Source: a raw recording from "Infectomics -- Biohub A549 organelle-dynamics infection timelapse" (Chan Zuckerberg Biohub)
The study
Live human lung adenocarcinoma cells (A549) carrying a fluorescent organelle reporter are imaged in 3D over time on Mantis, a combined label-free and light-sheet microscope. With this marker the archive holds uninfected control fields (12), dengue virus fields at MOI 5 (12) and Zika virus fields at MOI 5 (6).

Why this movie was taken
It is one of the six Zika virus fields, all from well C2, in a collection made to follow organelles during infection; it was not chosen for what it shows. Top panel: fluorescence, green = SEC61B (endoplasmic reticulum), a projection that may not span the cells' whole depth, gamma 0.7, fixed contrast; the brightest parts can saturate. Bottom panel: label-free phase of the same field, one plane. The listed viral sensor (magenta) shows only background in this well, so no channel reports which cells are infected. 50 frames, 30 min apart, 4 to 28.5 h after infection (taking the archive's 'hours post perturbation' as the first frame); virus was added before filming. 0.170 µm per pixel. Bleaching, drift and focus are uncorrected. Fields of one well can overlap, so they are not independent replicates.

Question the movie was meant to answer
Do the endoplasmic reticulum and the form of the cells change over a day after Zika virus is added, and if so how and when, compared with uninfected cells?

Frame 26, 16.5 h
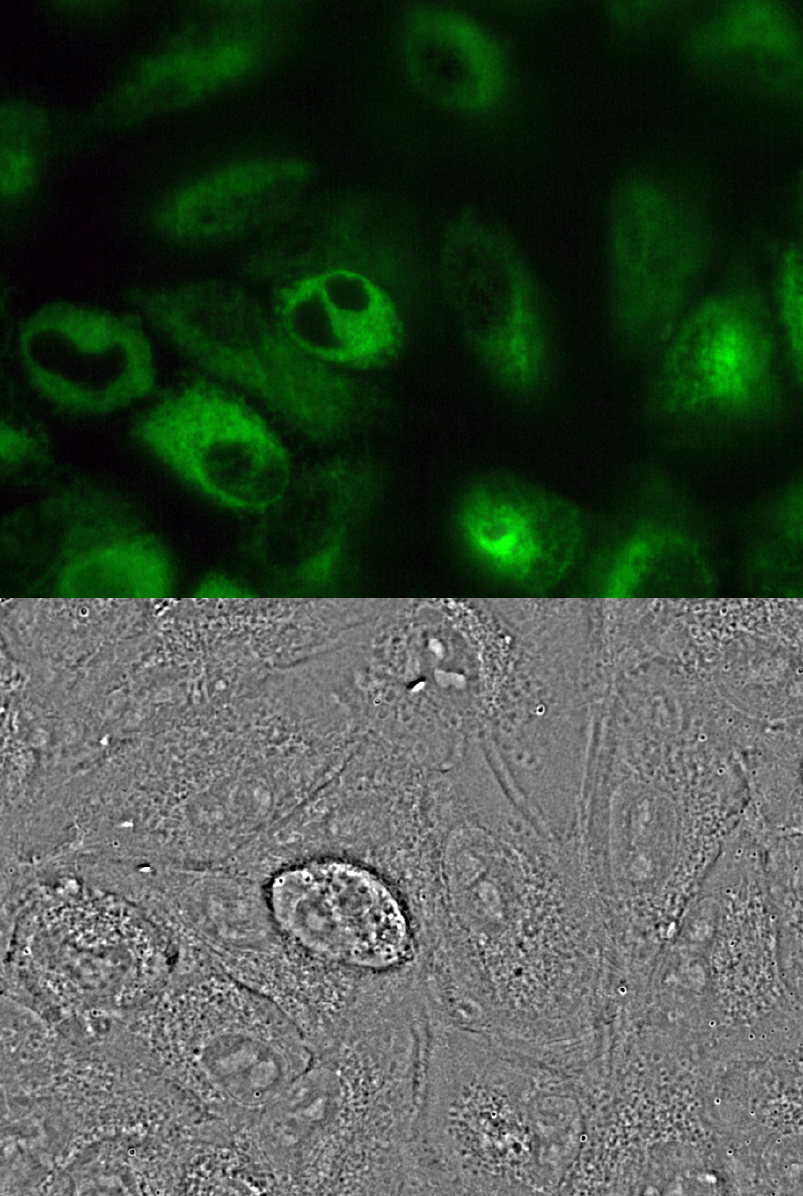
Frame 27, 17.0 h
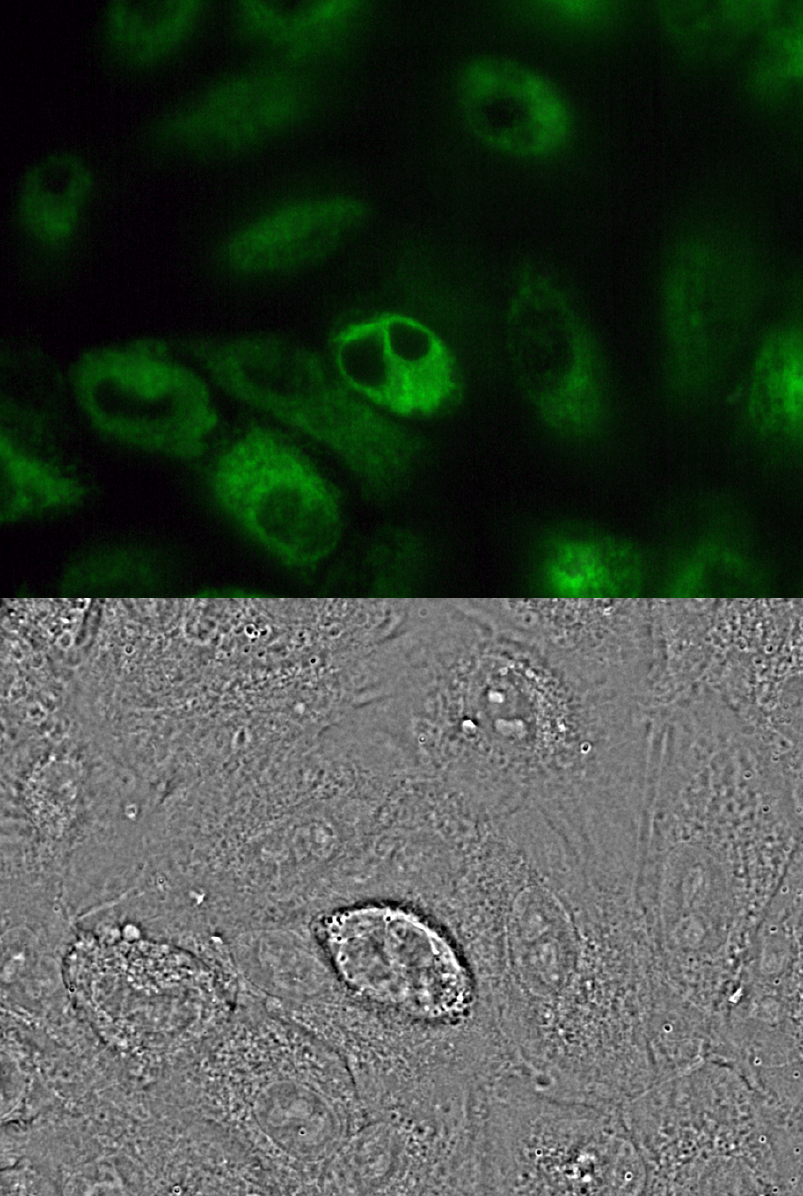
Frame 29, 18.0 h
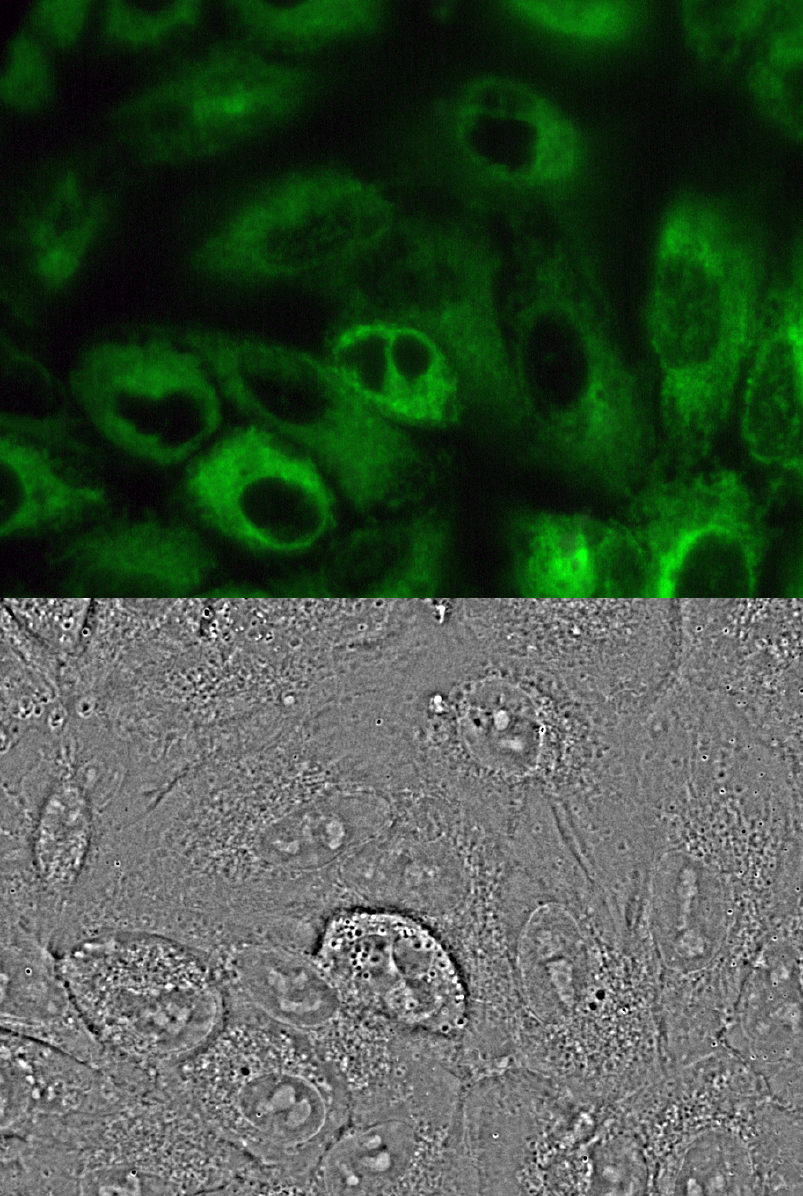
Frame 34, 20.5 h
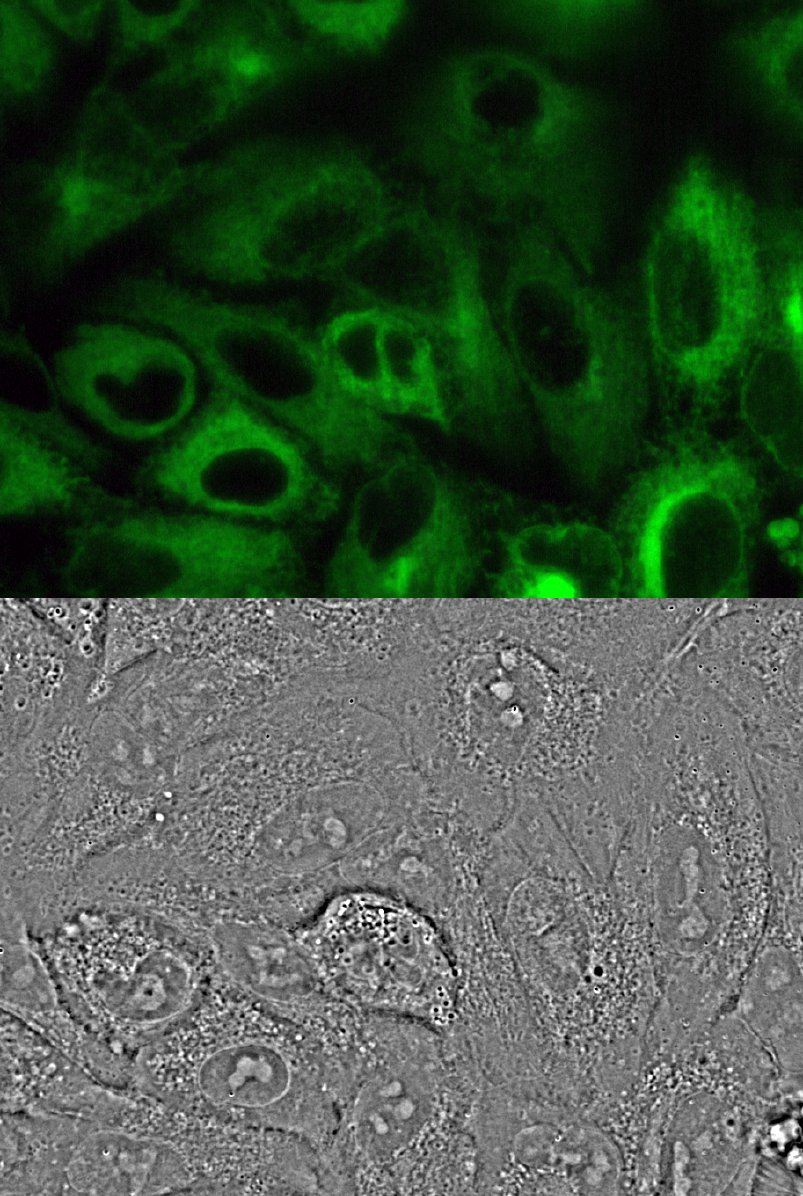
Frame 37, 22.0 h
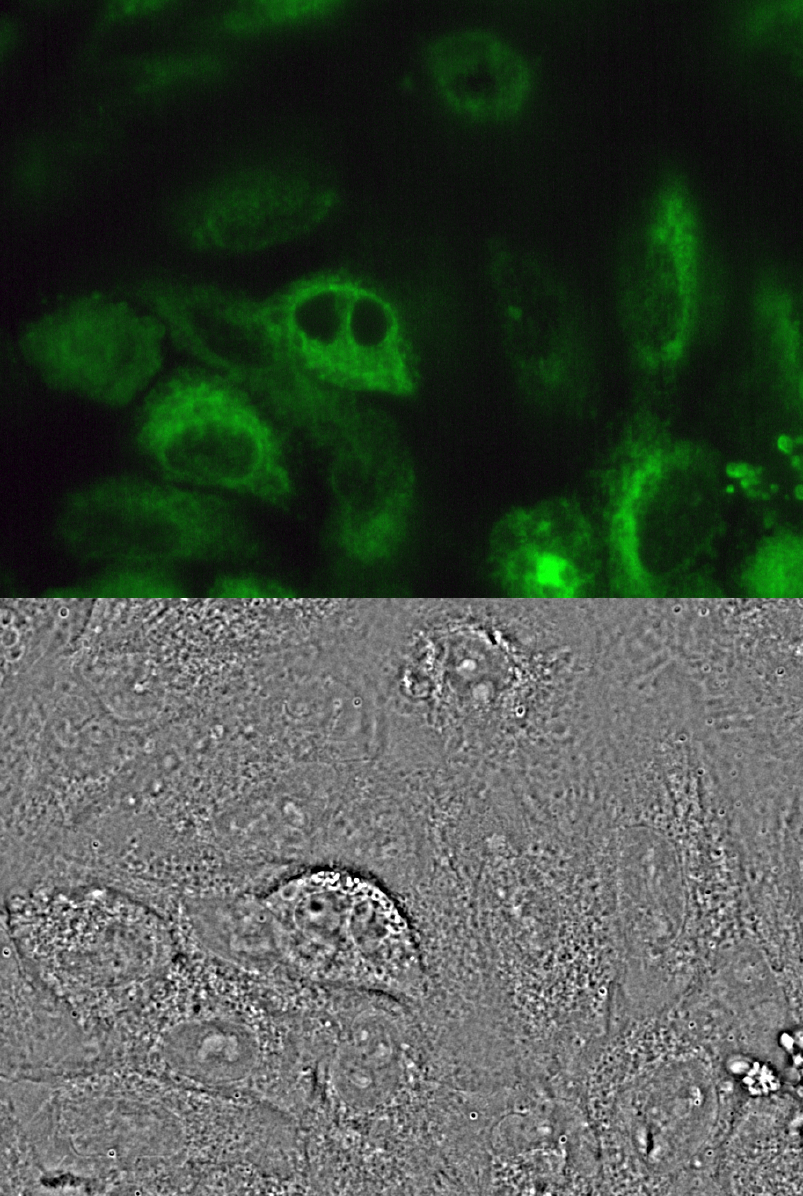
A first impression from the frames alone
The crescent-bearing cell is probably a third cell and not a daughter of the brightest cell, so dense one-sided ER occurs without an observed division. This corrects my notes. From 15.5 to 18 h, using the narrow cell as a drift reference, the two bright masses map onto the cell at the right edge (sharp nuclear rim, its mass clipped by the edge) and the cell at the lower edge (compact mass beside a lobed nucleus). The crescent cell maps onto a broad, dimmer neighbour that was cut by the field edge at 15-15.5 h. Three separate nuclear rims are visible from about 18 h and again at 28.5 h. The crescent is first seen faintly at 16.5 h, is strong by 18 h and lasts to the end. Post-mitotic organisation is therefore no longer its default explanation. Cell polarity, nuclear indentation or, as a guess, Zika replication membranes become relatively more likely.

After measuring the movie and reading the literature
Crescent cell is a neighbour, not a daughter
In a field given Zika virus, the one cell with a dense crescent of endoplasmic reticulum beside its nucleus was already a separate, undivided neighbour while the brightest cell was dividing, and its reticulum was one-sided hours earlier than the first reader thought.

Three limits come first. No viral signal tells whether this cell was infected. A score for compact one-sided ER did not separate Zika from uninfected fields. And the claimed onset at 16.5 h is contradicted.

The crescent cell is not a daughter of the brightest cell. Its interphase nucleus is visible at the lower edge at 10.5 h, before that cell divides, and at 11.5 h beside the two rounded mitotic bodies. Both daughters and the crescent cell are then separately present in 10 of 10 frames from 14.5 to 19 h, through a focus excursion, and again at 25-28.5 h. This is one cell and one division, tracked by eye with local template matching as support; rigid registration is not exact, since cells moved by different amounts.

The crescent is real. The left side is 4.0-9.8 times brighter than the right in 21 of 22 frames from 18 h; the exception, 1.3, is a failed fit in a defocused frame. Its width grows from 2.9 to 5.8 µm, and the nucleus is concave beneath it by the end. It is not saturated in 3 of 3 frames checked.

But ER was already 2.6-5.7 times brighter on that side in 10 of 10 frames from 11.5 to 16 h. What changed was width: 5.4-9.5 µm before the excursion and 3.2-4.2 µm after it. Because focus shifted exactly then, the projection may not span the cell, and the cell was moving in from the edge, this narrowing could be produced by the sampled height. The crescent itself persists across focus and is unlikely to be such a product.

So 'dense one-sided ER without an observed division' holds for this cell from about 10 h. An earlier division out of view is not excluded. Removing one division as the cause does not favour the virus: the score was met by 11-13% of late nuclear measurements in three Zika fields, 13% in one dengue field, and 4% and 11% in two uninfected fields. These are repeated frames of few cells in one well per condition. Early values were higher in two of three Zika fields than in controls, which is a starting difference and not an onset.

The nearest paper opened, PMC8699624, describes Zika gathering ER beside a bean-shaped nucleus by 24 h, and PMC10754076 shows live perinuclear compartments of 50-300 µm² from 16 h. Place, time and size fit, but so does ordinary polarity. I hold viral gathering and polarity about equal, near 43% each, and an earlier unseen division near 10% (inference). What remains new is only a lineage correction for one cell. Staining that cell type for dsRNA and a centrosome marker would separate the two.

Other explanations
1. Ordinary cell polarity, eccentric nucleus and centrosomal ER crowding, not viral: about 43%. For: one-sided by 11.5 h; control nuclei reach asymmetry/compaction of 4.9/3.8 (B1 001000, frame 43) and 5.8/2.7 (B1 002001, frame 30), against 5.4/4.9 in the crescent cell. Against: by eye, no control cell displayed in a check has as narrow and bright a band. 
2. Lasting arrangement from an unseen division before about 10 h: about 10%. For: nucleus off-field earlier; 2 of 2 daughters of the bright cell formed one-sided masses within 0.5-1.5 h of dividing. Against: no rounding of the visible body from about frame 9. 
3. Daughter of the brightest cell: <2%; its interphase nucleus coexists with both mitotic bodies. 
4. Focus or projection: about 2% for the crescent as a whole (seen in 21 of 22 frames at several heights), but perhaps 40% for the apparent 16-18 h narrowing.

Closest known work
Nearest, PMC8699624 (opened, passages): in Zika-infected SNB19 cells ER condenses into one compartment beside a bean-shaped nucleus; 23% of infected cells at 12 h, 79% at 24 h. Same: juxtanuclear dense ER, concave nucleus, timing. Differs: infection is stained there; here one A549 cell of unknown infection. Left as new: only this cell's lineage correction. 
PMC10754076 (opened, passages): live ER imaging of Zika-infected HeLa cells, perinuclear compartments of 50-300 µm² rising from 16 h. Same: perinuclear gathering, overlapping size (44-118 µm²). Differs: scattered clusters that merge, which I did not see. 
PMC9640912 (opened, passages): perinuclear ER signal rises in live dengue-infected but not mock U2OS cells. 
PMC7708840 (not opened; abstract): Zika induces dense central ER tubular matrices. 
PMC9120458 (not opened; abstract): perinuclear ER accumulation and nuclear position in migrating cells, a non-viral precedent.

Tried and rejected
Edge-strip fluorescence matching to two same-well fields gave inconsistent positions (scores 0.4-0.9), so the cell's earlier history could not be recovered; phase strips were not matched. First drift script failed, rerun in a check. Automatic nucleus detection misses edge-touching nuclei, so it scores the crescent cell only late, in frames 44-49, where it ranks among the highest of its field; this is its positive control. Asymmetry alone was dropped as a virus score because dim cells beside bright neighbours also score high. Early values of the combined score were 0.15, 0.16 and 0.03 in the three Zika fields, 0.16 in dengue and 0.00 and 0.025 in controls: a difference already present at the start and not a response over time; wells were not replicated here.

